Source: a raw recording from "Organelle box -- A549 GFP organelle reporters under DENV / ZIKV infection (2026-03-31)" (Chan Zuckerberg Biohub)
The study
Live human A549 lung adenocarcinoma cells, each well carrying one GFP-tagged organelle marker, were imaged every 6 h in two uninfected wells, a dengue-virus well and a Zika-virus well. The collection allows organelles to be compared across these conditions. For this marker, dengue and uninfected fields are listed.

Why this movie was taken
It is one of 9 fields from dengue well C4; 17 fields come from uninfected wells A4 and B4. It was not chosen for what it shows and may be uneventful. Left: GFP-tagged PEX3, a peroxisome marker, as a maximum projection that may not span the cells' whole depth (gamma 0.7, reduced in size, brightest parts can saturate). Right: one plane of label-free phase, reconstructed from brightfield. Spinning-disk confocal, 0.352 µm per pixel. Only 4 frames, at 0, 6, 12 and 18 h after the first; filming began an unspecified few hours after virus was added, dose not given. No channel reports which cells are infected. Cells can move, divide or detach unseen between frames. Contrast is fixed across the marker's movies, with no added correction for bleaching, drift or focus. Fields of one well may overlap and are not independent replicates.

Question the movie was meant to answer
Do the number, brightness or distribution of PEX3-labelled peroxisomes, or the cells' shape and number, change over 18 h in a dengue-virus well, and does any change differ from uninfected wells?

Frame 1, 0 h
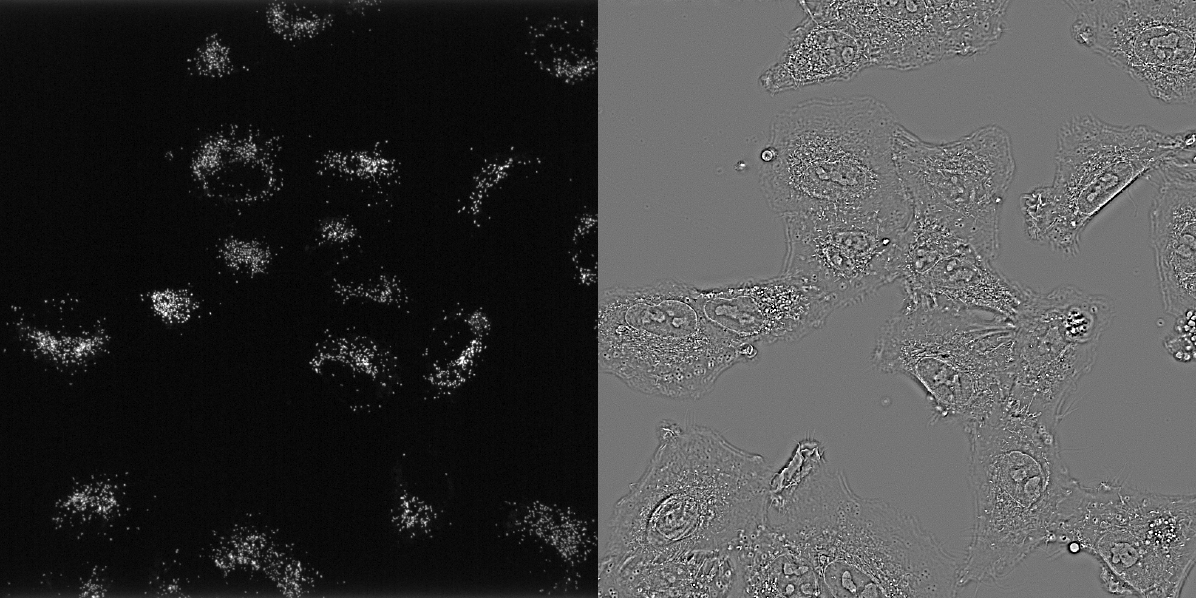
These A549 cells carry PEX3-GFP, so each bright punctum is a peroxisome or a tight group of them. Peroxisomes oxidise very-long-chain fatty acids, handle hydrogen peroxide and help make ether lipids; they also carry MAVS, an antiviral signalling adaptor. PEX3 sits in their membrane and docks PEX19, the chaperone that delivers new membrane proteins. In other work, dengue and West Nile capsid proteins bound PEX19, and infected cells lost peroxisomes and early interferon signalling. This experiment asks whether such a loss, or a redistribution, develops in a dengue-virus well.

At this first time point the cells keep abundant, separate peroxisomes gathered around the nucleus. Some form a crescent along one side of it, one large cell has a ring surrounding it, and others hold a compact cluster, while the thin cell margins are nearly empty. Motors on microtubules probably maintain this central bias, although the thicker cell centre also contributes to it in a projection. Most cells are flat and spread, with broad lamellae, intact nuclei and clear nucleoli; a few contain clusters of large refractile vesicles of unknown origin. Nothing indicates widespread cell death, but infection may already be under way, so this is not an uninfected baseline.

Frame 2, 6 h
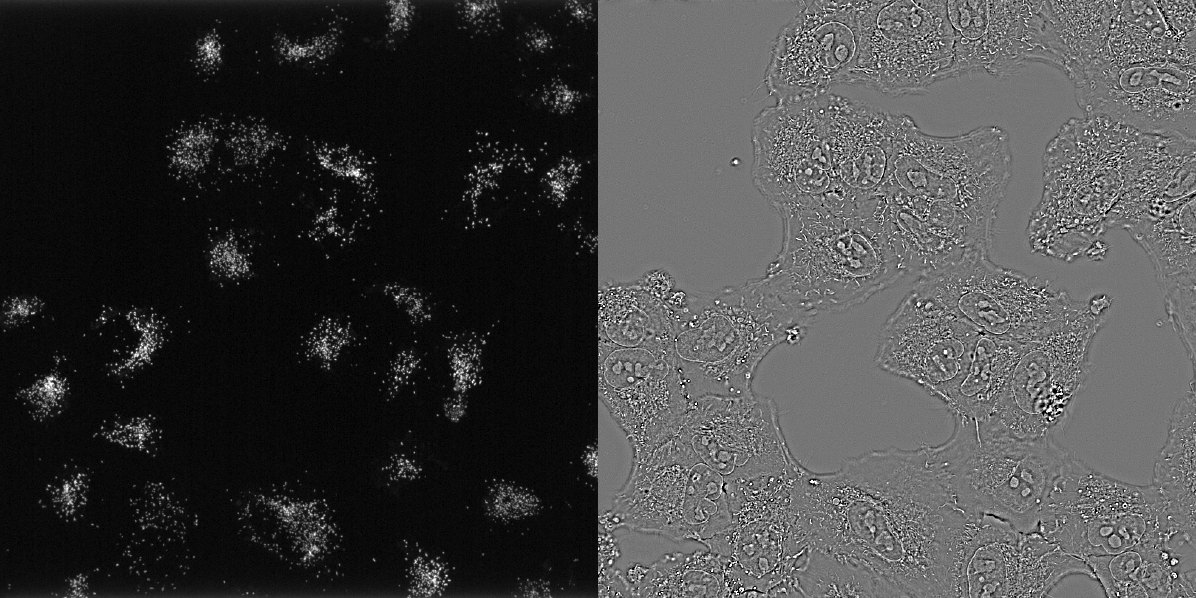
The cells have kept growing and moving, and their peroxisome population has kept pace. More nuclei and PEX3-positive clusters now occupy the field, and the cells have joined into tighter sheets with smooth free edges. Division and migration into view probably both contribute. The large cell that had a ring of peroxisomes has apparently been replaced by two adjoining cells, each with its own nucleus and peroxisome cluster. This fits an unseen division in which both daughters inherited peroxisomes, although a neighbour moving in could look similar.

Most cells still hold many separate puncta beside the nucleus, in crescents or compact clusters, so there is no general loss of peroxisomes. One spread cell near the lower left has sparser, dimmer puncta; ordinary variation in reporter expression or peroxisome number could explain that as readily as infection. A hazy signal overlies the persistent refractile vesicles in another cell, possibly autofluorescence or PEX3-GFP in degradative compartments.

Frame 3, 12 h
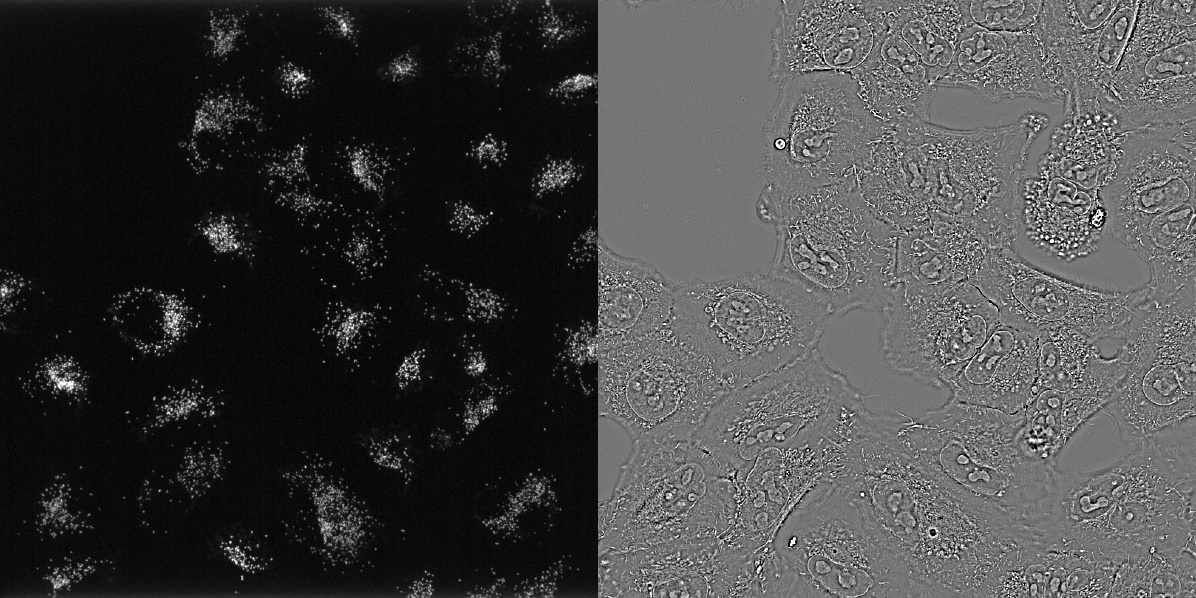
The population keeps expanding and closing its sheet, and its peroxisomes stay abundant. The central gap has narrowed as cells spread and new ones join, and most cells still hold many discrete PEX3 puncta beside the nucleus. In one flat cell at the left, the crescent now extends as a thin ring around the nucleus while staying densest on one side, so peroxisomes have been repositioned rather than lost. The sparse, dim cell, if correctly followed, keeps its puncta, now more tightly grouped, which argues against progressive loss there.

Near the upper right, a spread cell with scattered peroxisomes has apparently given way to a retracted, heavily blebbed pair, each with a compact PEX3 cluster and what looks like its own nucleus. Daughters re-spreading after an unseen division could look like this, but early death, viral or otherwise, is also possible; whether they flatten or detach by 18 h should help distinguish these. The vesicle-laden cell persists with its faint haze.

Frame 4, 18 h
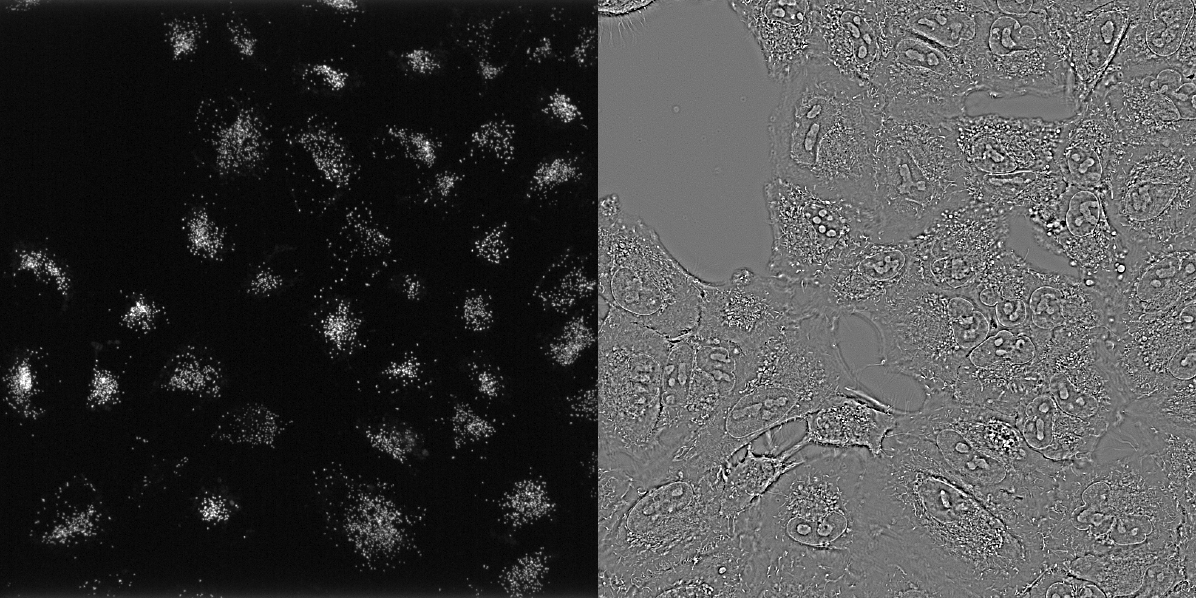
The peroxisomes persist through 18 h while the sheet keeps filling in: cells now cover about 90% of the field, against 86% at 12 h, and most still hold many discrete PEX3 puncta near the nucleus. The blebbed pair at the upper right has apparently flattened, with two clear nuclei, separate clusters of bright puncta and only residual surface beads. This favours daughters re-spreading after division over early death. At the upper-left edge a rounded cell with retraction fibres and PEX3 puncta has appeared; it is probably in mitosis, though it is mostly out of view.

At the left, the perinuclear ring is gone, and several compact clusters and narrow, adjoining cells occupy that region. Division, movement or repositioning along microtubules could each explain this.

Near the lower centre, two cells have contracted into compact bodies with taut edges and gaps around them. One carries many dim puncta and the other only a scattered few; both sets are well below the field's typical brightness. If both came from the dim cell followed earlier, it may have divided and shared its peroxisomes unequally; low reporter expression or infection remain possible. Contracted cells and cells with dim puncta also occur in the uninfected wells, so neither feature identifies infection. This field shows no population-wide loss.

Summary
Peroxisomes in these A549 cells stayed abundant and centred on the nucleus while the population grew. PEX3 sits in the peroxisome membrane and docks PEX19, which delivers new membrane proteins [PMC10995880], so PEX3-GFP puncta mark peroxisomes or tight groups of them. At 0 h, spread cells covered about 65% of the field and held separate puncta in crescents, clusters and a ring. By 6 h more nuclei and clusters were present, and the ring-bearing cell had apparently become two cells, each with peroxisomes. At 12 h the sheet had expanded further; a flat cell at the left had a perinuclear ring, and a blebbed pair had appeared at the upper right. By 18 h cells covered about 90%, that pair had apparently flattened, favouring division over death, and a rounded, probably mitotic cell had appeared at the edge; two contracted cells near the lower centre held few or dim puncta. Growing cells probably make new peroxisomes, by growth and fission or from new precursors, and share them at division, while kinesin and dynein move them on microtubules [PMC5888202]. The 6 h gaps hide these steps.

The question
This field shows no dengue-specific change. Cell number rises clearly, from about 20 nuclei to more than 40, through division, migration into view or both. Resolvable puncta rise from about 1,440 to 2,250, a lower limit because crowded ones merge, and their typical brightness is flat, so there is no population-wide loss or dimming. Four fields from the two uninfected wells behave alike: cells spread and multiply, puncta increase by about 45 to 80%, and peroxisomes stay near the nucleus. Puncta per PEX3-bearing region fall only slightly here (median about 52 to 46) and change by a similar small amount, up or down, in the other fields. Total PEX3 signal grew 1.5-fold here and 1.3-fold in another dengue field, against about 1.6-fold in the uninfected fields; two fields from one well are too few to call that an effect. Contracted and blebbed cells and cells with dim puncta also occur uninfected. Others found fewer peroxisomes in dengue- and West Nile-infected cells, with PEX19 degraded [PMC6678468], although a later study found that Zika capsid unable to bind PEX19 still reduced them [PMC8874546]. A loss confined to a minority of infected cells, or arising later, could be missed because infected cells are unmarked and 0 h is after virus addition.

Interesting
1. Peroxisome content differs strongly between neighbours. A large cell near the lower centre holds a broad, dense population from 6 h on, while the contracted cells nearby hold few or dim puncta at 18 h. Uninfected fields vary about as much, so infection is not needed to explain it; cell size, reporter expression or inheritance may. The difference is clear, its cause unknown. Test: count puncta against cell volume, with endogenous PMP70 and dengue NS3 or envelope staining.

2. Perinuclear rings appear and disappear (0 and 12 h, in different cells). Rings also occur in uninfected wells, so they probably reflect ordinary repositioning with the centrosome or cell shape. I am sure of the rings, less of cell identity. Test: image every few minutes with a microtubule marker, with and without nocodazole.

3. A faint haze accompanies the refractile vesicles in all four frames, apparently in one cell and already at 0 h, with puncta packed among it. It could be PEX3-GFP in degradative compartments, hence pexophagy, or autofluorescence; similar haze over refractile debris in an uninfected field makes autofluorescence plausible. Confidence is low. Test: image GFP-free cells, stain LAMP1, and use a pH-sensitive tandem peroxisome reporter.

